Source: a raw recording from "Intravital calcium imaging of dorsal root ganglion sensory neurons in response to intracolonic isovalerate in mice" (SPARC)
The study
The authors image the exposed L6 dorsal root ganglion of live, isoflurane-anaesthetised NaV1.8-GCaMP6s mice on a confocal microscope. Isovalerate (200 μM) is delivered into the colon through a rectal catheter. A separate group gets alosetron, a 5-HT3 receptor antagonist, 10 minutes beforehand; both sexes are used.

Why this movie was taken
It is one recording of many, collected to compare sensory neuron activity at baseline and after isovalerate, with or without alosetron. This mouse is in the group without alosetron. Grey is GCaMP6s in NaV1.8 neurons, brighter when calcium rises. Single panel, 512 by 512 pixels, 1.66 µm per pixel (about 850 µm across); 376 frames, about 1 s apart, from 0 to about 381 s. When the enema is given, and which protocol step this file covers, is not recorded, so it may hold baseline, stimulus or both. Frames are lightly smoothed, gamma 0.7, with one contrast for the whole movie; brightness cannot be compared between movies. Movement is not corrected, so shifts of tissue or focus can change brightness. The recording was not chosen for what it shows and may be uneventful.

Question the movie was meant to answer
Does the calcium signal of L6 sensory neurons change during the recording, and if so in which cells and when?

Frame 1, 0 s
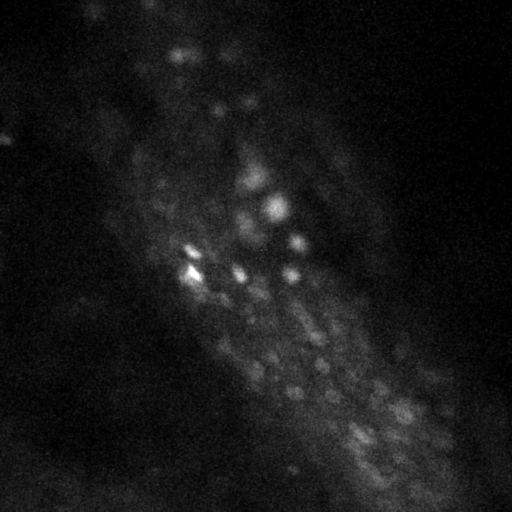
The ganglion holds the cell bodies of L6 sensory neurons, whose axons run from peripheral tissues, including the distal colon, to the spinal cord. GCaMP6s is expressed in the NaV1.8 population, mostly nociceptors and other small-to-medium afferents. When spikes invade a soma, voltage-gated calcium channels open and GCaMP6s brightens, then fades over a second or more as calcium is cleared, so this sampling favours bursts over single spikes.

Isovalerate is a branched fatty acid made by gut bacteria. In other work it excites enterochromaffin cells, whose serotonin activates 5-HT3 receptors on nearby afferent endings; alosetron tests that step. Only a minority of L6 neurons are expected to supply the colon, so any response should be sparse.

Most labelled neurons now sit dim along the oblique ganglion, consistent with low resting calcium. A few compact somata in its middle are much brighter, including two neighbours at one margin, the lower with a dimmer body beside or beneath it. These may be firing, but strong reporter expression, raised resting calcium from injury, or a favourable focal depth would look the same in one frame. Hazy somata probably lie out of focus. Only change over time can separate these, and whether isovalerate has arrived is unknown.

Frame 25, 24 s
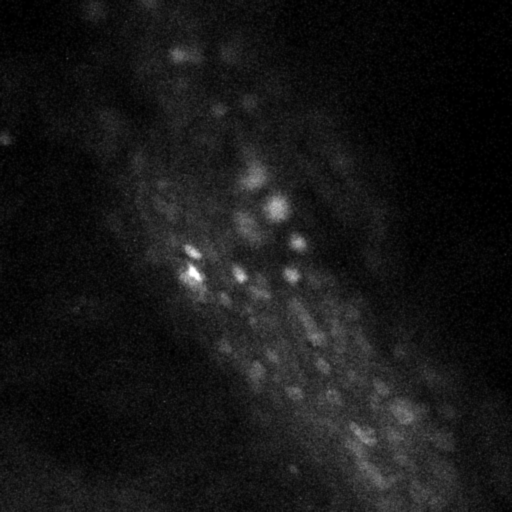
The L6 neurons are nearly silent over these 24 s, with one brief, weak exception. A faint soma at the ganglion margin opposite the bright pair brightens to roughly one and a half times its usual GCaMP6s signal at about 4 s and is close to rest again within about 5 s, as a few spikes in one cell would do. The other dim somata stay dim, so no synchronous volley is reaching the ganglion.

The bright somata, including the marginal pair and the larger round cell in the middle, show no rise and decay. Most lose a few per cent, and the lowest of the bright central cells loses nearly a tenth. That weakens the idea that they fire in separate bursts. Strong reporter expression or persistently raised resting calcium, perhaps from surgical exposure, fits better, although regular tonic firing could also hold calcium on a plateau; the slow loss may be bleaching or focus. The lower cell of the pair is so bright at its core that a further rise there could not be seen.

This stretch can serve as a reference for later changes, but not as proof of a pre-isovalerate baseline.

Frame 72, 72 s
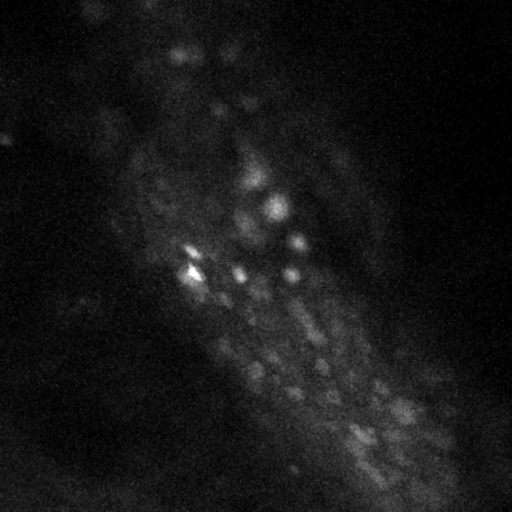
The L6 neurons remain almost quiet for another 48 s, but one small soma shows a weak calcium rise. This cell, on top of a large hazy soma in the lower ganglion, is barely visible at rest; from about 47 to 54 s its GCaMP6s signal stands some 30 to 55% higher and then falls back. A rise that lasts several seconds in one cell, while its neighbours hold, fits a short run of spikes better than a focus shift. No shared increase runs along the ganglion, so if isovalerate is already in the colon it has not driven a strong discharge in the neurons in focus.

The marginal pair and most bright central cells show no transients, so irregular bursting is an unlikely source of their signal. The lowest bright central cell keeps fading, by about 15% since the start, while the bright cell just above it changes by only a few per cent. Calcium slowly falling from a raised level could do this, but a small local focus change or unequal bleaching would look the same.

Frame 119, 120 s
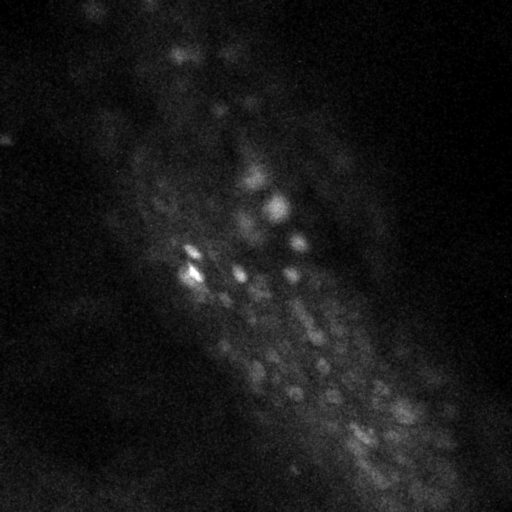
A few L6 neurons fire in scattered short bursts during this interval, the clearest activity so far. A hazy, out-of-focus soma toward the upper ganglion brightens between about 83 and 88 s. A lower-ganglion soma rises by about 70% over 85 to 93 s, and a faint cell higher along the ganglion nearly doubles at 91 to 94 s. The elongated bright cell near the lower end then gains about 70% at 111 to 114 s. Each returns to rest within seconds while its neighbours hold, so local calcium entry explains these rises better than a focus shift.

The cells lie far apart and fire mostly one at a time, which fits sparse spontaneous firing or separate small inputs. In other work about 4% of lumbar ganglion neurons showed spontaneous transients under anaesthesia (PMC6625980), so such events do not require isovalerate.

Several dim somata have a darker centre, as expected when GCaMP6s stays in the cytoplasm. The bright round central cell looks evenly filled. In cultured cortical neurons, nuclear filling goes with heavy GCaMP expression and poor health (PMC5904127), but blur could also hide its nucleus, so this is only a weak hint.

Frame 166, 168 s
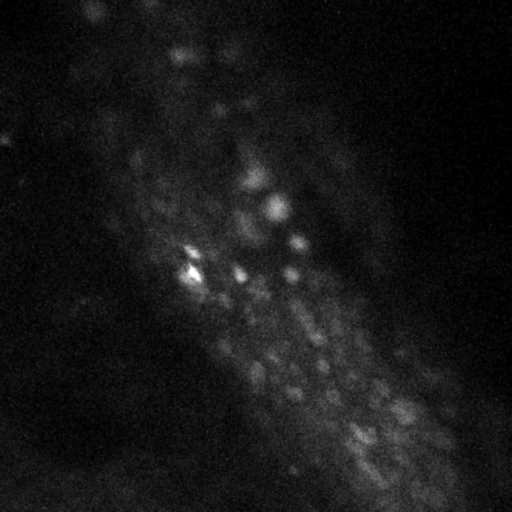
The L6 neurons are back at rest from 120 to 168 s. No soma shows a clear GCaMP6s rise and decay; the only gains are a second or two long and too weak to call firing. Some dim somata in the lower ganglion blur slightly; their neighbours soften with them and none fades progressively, so a small focus shift explains this better than falling calcium.

Most of the bright cells still show no transients, which makes intermittent firing an unlikely source of their signal but cannot separate heavy reporter expression from a fixed high resting calcium. The lowest bright central cell differs: it has now lost about 30% of its starting signal, far more than the cell above it. It may be recovering from raised calcium, perhaps caused by exposure, or slipping out of focus.

The quiet does not yet argue against the isovalerate pathway. If the enema has been given, the fatty acid must still reach enterochromaffin cells through mucus, and serotonin must then excite nearby endings, which could add a delay. The responding colonic afferents may also lie outside this focal plane.

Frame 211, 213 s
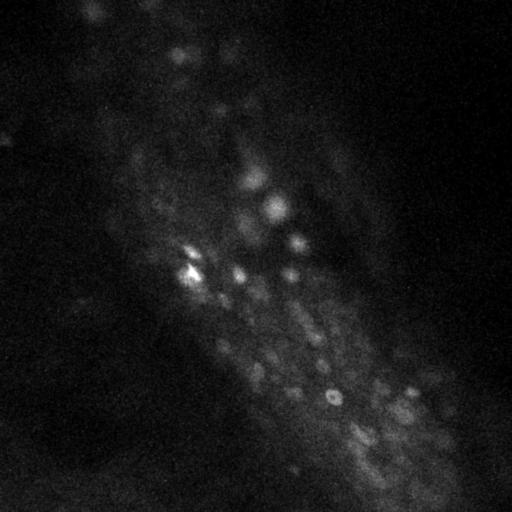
Two L6 neurons in the lower ganglion fire strongly, one well before the other. The small soma on top of the large hazy cell leads: its GCaMP6s signal more than triples at 196 s, falls partway, peaks again at about 4 times rest at 201 to 202 s, nearly recovers by 206 s, then climbs to a third high level from 209 s. Such repeated rises probably report a train of bursts, each adding calcium before pumps and exchangers finish clearing the last. The second neuron stays dim until about 212 s and by 213 s is a bright ring at twice its resting signal. The ring fits calcium rising in cytoplasm that holds GCaMP6s around a reporter-poor nucleus.

Their neighbours neither gain signal nor sharpen, so a focus shift is unlikely. The 16 s lead of the small soma argues against one instantaneous volley reaching both cells, though a lasting or slowly spreading stimulus could still recruit them in turn. Colonic afferents excited by serotonin after isovalerate, distension from the enema, another stimulus or coincidental spontaneous firing would all look like this, and neither cell's target is known. The marginal pair and bright central cells did not join in.

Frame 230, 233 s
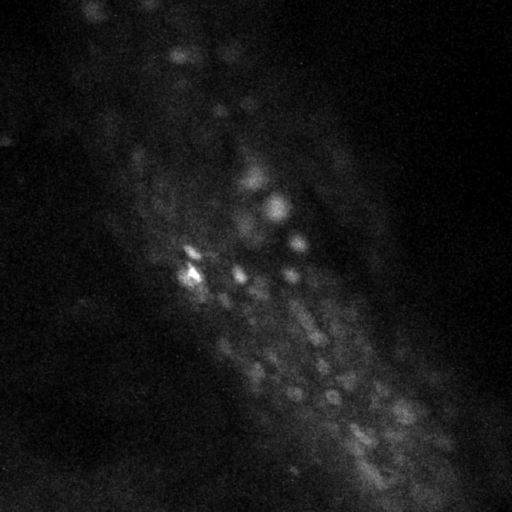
The discharge spreads to more L6 neurons while the first two wind down. The ring cell peaks at about 215 s, nearly four times its resting GCaMP6s signal, and loses most of that gain by 219 s. It then rises again to roughly 1.6 to 1.8 times rest at 224 s and at 228 to 230 s, so it keeps firing in weaker bursts rather than stopping. The small soma beside the large hazy cell holds its high level until about 216 s and is almost back to rest by 229 s.

A third neuron, at the lower end of the elongated bright structure, doubles its signal at 217 s, just after the ring cell, and peaks again at 226 s. A soma near the margin that carries the bright pair fires a single short burst at 226 s. A hazy soma in mid-ganglion rises more slowly, by about half at 229 s. From 230 s a soma right beside the ring cell also brightens and is still rising.

Staggered recruitment across several hundred micrometres within 20 s suggests a shared input lasting many seconds, such as a gut contraction, distension or serotonin release, though chance clustering of spontaneous bursts is not excluded. The marginal pair and bright central cells show no burst.

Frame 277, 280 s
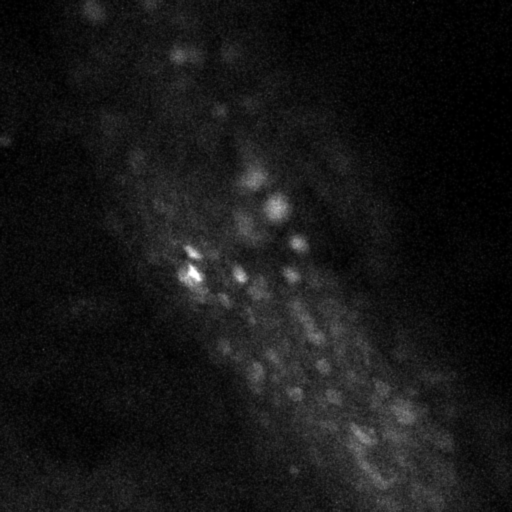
Short bursts continue to pass between L6 neurons, so the ganglion does not simply return to rest. The soma beside the ring cell peaks twice, at about 235 and 239 s, at more than double its resting GCaMP6s signal, and is back at rest by about 245 s. The ring cell adds one more small rise at 237 s as its neighbour dips between peaks, then settles as a faint ring. A hazy soma toward the upper ganglion stays raised by about half from roughly 235 to 258 s.

A dim cell at the margin below the bright pair, next to the one that fired at 226 s, rises at 238 to 241 s and then triples its signal at 261 s. The small soma on the large hazy cell fires again at 276 to 280 s, to about 2.7 times rest. Nearby somata keep their signal and sharpness, so a focus shift is unlikely.

New cells keep joining as others fall silent, and none discharges steadily. That fits intermittent input reaching different endings, or clustered spontaneous firing, better than strong chemical drive acting on all responders together. The marginal pair and bright central cells show no bursts. Isovalerate cannot be ruled in or out without the enema time.

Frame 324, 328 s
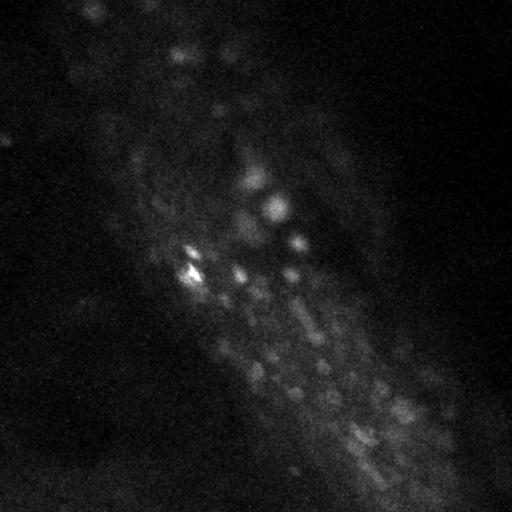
Three L6 neurons fire briefly and in turn, while most of the population stays quiet. The ring cell begins to brighten at 282 s, peaks at about twice its resting GCaMP6s signal at 285 s and is near rest by 292 s. It is the same soma that fired at 213 s, at the same place with the same dark nucleus. The soma beside it stays flat, so this is local calcium entry rather than a focus shift, probably after a short burst of spikes.

The ring cell again follows the small soma on the large hazy cell, whose own second burst was fading by 281 s. The small soma has now led the ring cell twice, by about 16 s and then about 6 s. That keeps a shared input possible, but the unequal delays suit chance just as well.

A faint cell high along the ganglion, which also fired near 92 s, nearly doubles its signal at 299 to 302 s. A different small soma beside the large hazy cell fires at 310 to 312 s. The marginal pair and bright central cells show no bursts. Bursts are single and short again, with no spreading or sustained recruitment that would suggest strong chemical drive.

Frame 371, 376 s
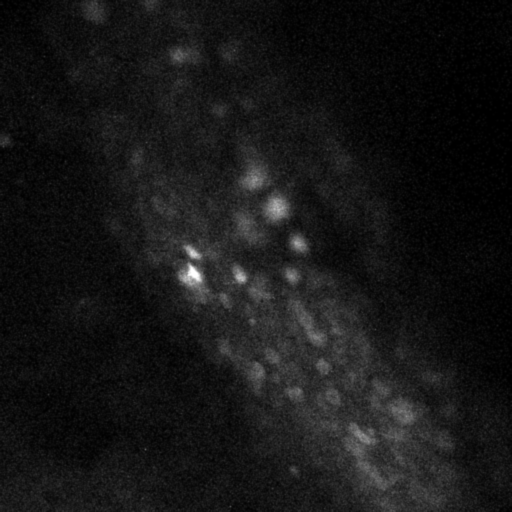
The L6 neurons are mostly at rest, with two short bursts. The dim cell at the margin below the bright pair, active at 261 s, fires again at 355 to 358 s, reaching about 1.7 times its resting GCaMP6s signal. A faint cell near the opposite margin rises by about two thirds at 363 to 366 s. The ring cell shows no gain in this stretch, so its slight changes in crispness are focus or noise, not renewed firing.

Over some six minutes, then, about a dozen cells show brief calcium rises. They were scattered before about 190 s, closest together between 192 and 286 s, and sparse again since. The marginal pair and most bright central cells never burst and only dimmed a little, so their signal probably reflects heavy reporter expression or fixed high calcium. The lowest bright central cell faded by about a third over the first 200 s and then levelled off.

The cluster would suit a temporary stimulus, mechanical or chemical, arriving near 190 s, but spontaneous firing can also bunch. Without the enema time it neither supports nor excludes an isovalerate response.

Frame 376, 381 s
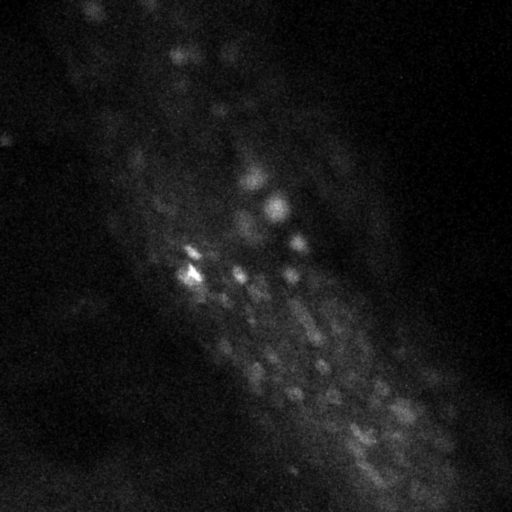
Almost all L6 neurons end the recording at rest. Over these last five seconds no soma completes a GCaMP6s rise and decay. One very faint cell near the margin opposite the bright pair gains about half its resting signal in the last two seconds, but it is barely visible and the recording stops before its fall, so this is only a possible burst. The changes in outline of the ring cell are flicker or a small focus shift. The neurons that fired earlier show no renewed burst, so nothing here suggests a building discharge.

The marginal pair and bright central cells hold their signal. Calling both of the pair neurons is uncertain: the lower one's jagged outline, unlike a rounded soma, together with its lack of any transient, leaves autofluorescent or damaged tissue possible too.

For the question asked, calcium changed briefly in about a dozen neurons, mainly in the lower ganglion, most densely between 192 and 286 s, and nearly all returned to rest. Linking those bursts to isovalerate would need the enema time.

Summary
L6 sensory neurons carry signals from the periphery, including the colon, to the spinal cord. When spikes invade a NaV1.8 soma, calcium enters and GCaMP6s brightens; it dims as calcium is cleared. Isovalerate is thought from other work to act indirectly, through enterochromaffin serotonin and 5-HT3 receptors on afferent endings (reviewed in PMC13257258).

Before about 190 s, single cells fired short, scattered bursts: two weak ones at 4 and 47 to 54 s, then four clear ones between 83 and 114 s. Activity then clustered. A small soma on a large hazy cell in the lower ganglion fired repeatedly from 196 s. A ring-shaped soma joined at 212 s and peaked near 215 s at almost four times rest, and a soma at the lower end of the elongated structure followed at 217 s. A marginal soma fired at 226 s, a soma beside the ring cell from 230 to 245 s, and another marginal cell at 261 s. The small soma fired again at 277 s and the ring cell at 285 s. Only isolated bursts followed, near 300, 311, 356 and 364 s. The marginal pair and bright central cells never burst, though several dimmed slowly and one lost about a third of its signal by 200 s.

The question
Yes, calcium changed, briefly and in about a dozen cells, with roughly eleven rises between 192 and 286 s against six in the 190 s before. The small soma and ring cell are the strongest: at 213 s both stand far above rest, and both are at rest at 120 and 328 s. The repeat at 285 s is the same ring cell. No neuron discharged steadily and there was no recruitment of the whole ganglion; out-of-focus activity could have been missed. The movie cannot say whether isovalerate caused the cluster: the enema time and the cells' targets are unknown, and spontaneous firing or gut movement would look alike. Brief transients of the same kind also occur in one of two alosetron-treated recordings examined, and are more numerous in two other isovalerate recordings, so their presence alone does not identify the stimulus. In other work about 4% of ganglion neurons were spontaneously active under anaesthesia (PMC6625980).

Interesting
1. The small soma and the ring cell, roughly 130 µm apart, fired in the same order twice, the small soma leading by about 16 s and then about 6 s. A shared, slowly building input from one organ is possible, but so is chance with only two episodes; confidence is low. Retrograde tracing from the colon, with simultaneous colonic pressure recording, would test it.

2. A soma about 25 µm from the ring cell became active some 15 s after the ring cell's main peak, while the ring cell was still firing weakly, and their late peaks alternated. In other work, injury can increase gap-junction coupling within sensory ganglia. Coupling here is a guess, weakened by the delay, the alternation and the neighbour's silence at 285 s. Repeated paired events and gap-junction blockers would test it.

3. The brightest structures never burst, and the large central soma looks evenly filled, whereas the ring cell showed a dark nucleus. The filled soma may be an overexpressing or unhealthy neuron, as nuclear filling indicates in cultured cortical neurons (PMC5904127), and the jagged marginal body may be autofluorescent or damaged tissue. The lowest bright central cell faded by a third while the one above it lost only about a tenth, so uniform bleaching is not enough; falling calcium or local focus could explain it. Imaging at calcium-insensitive excitation, a viability dye, z-stacks and reporter-negative controls could separate these.

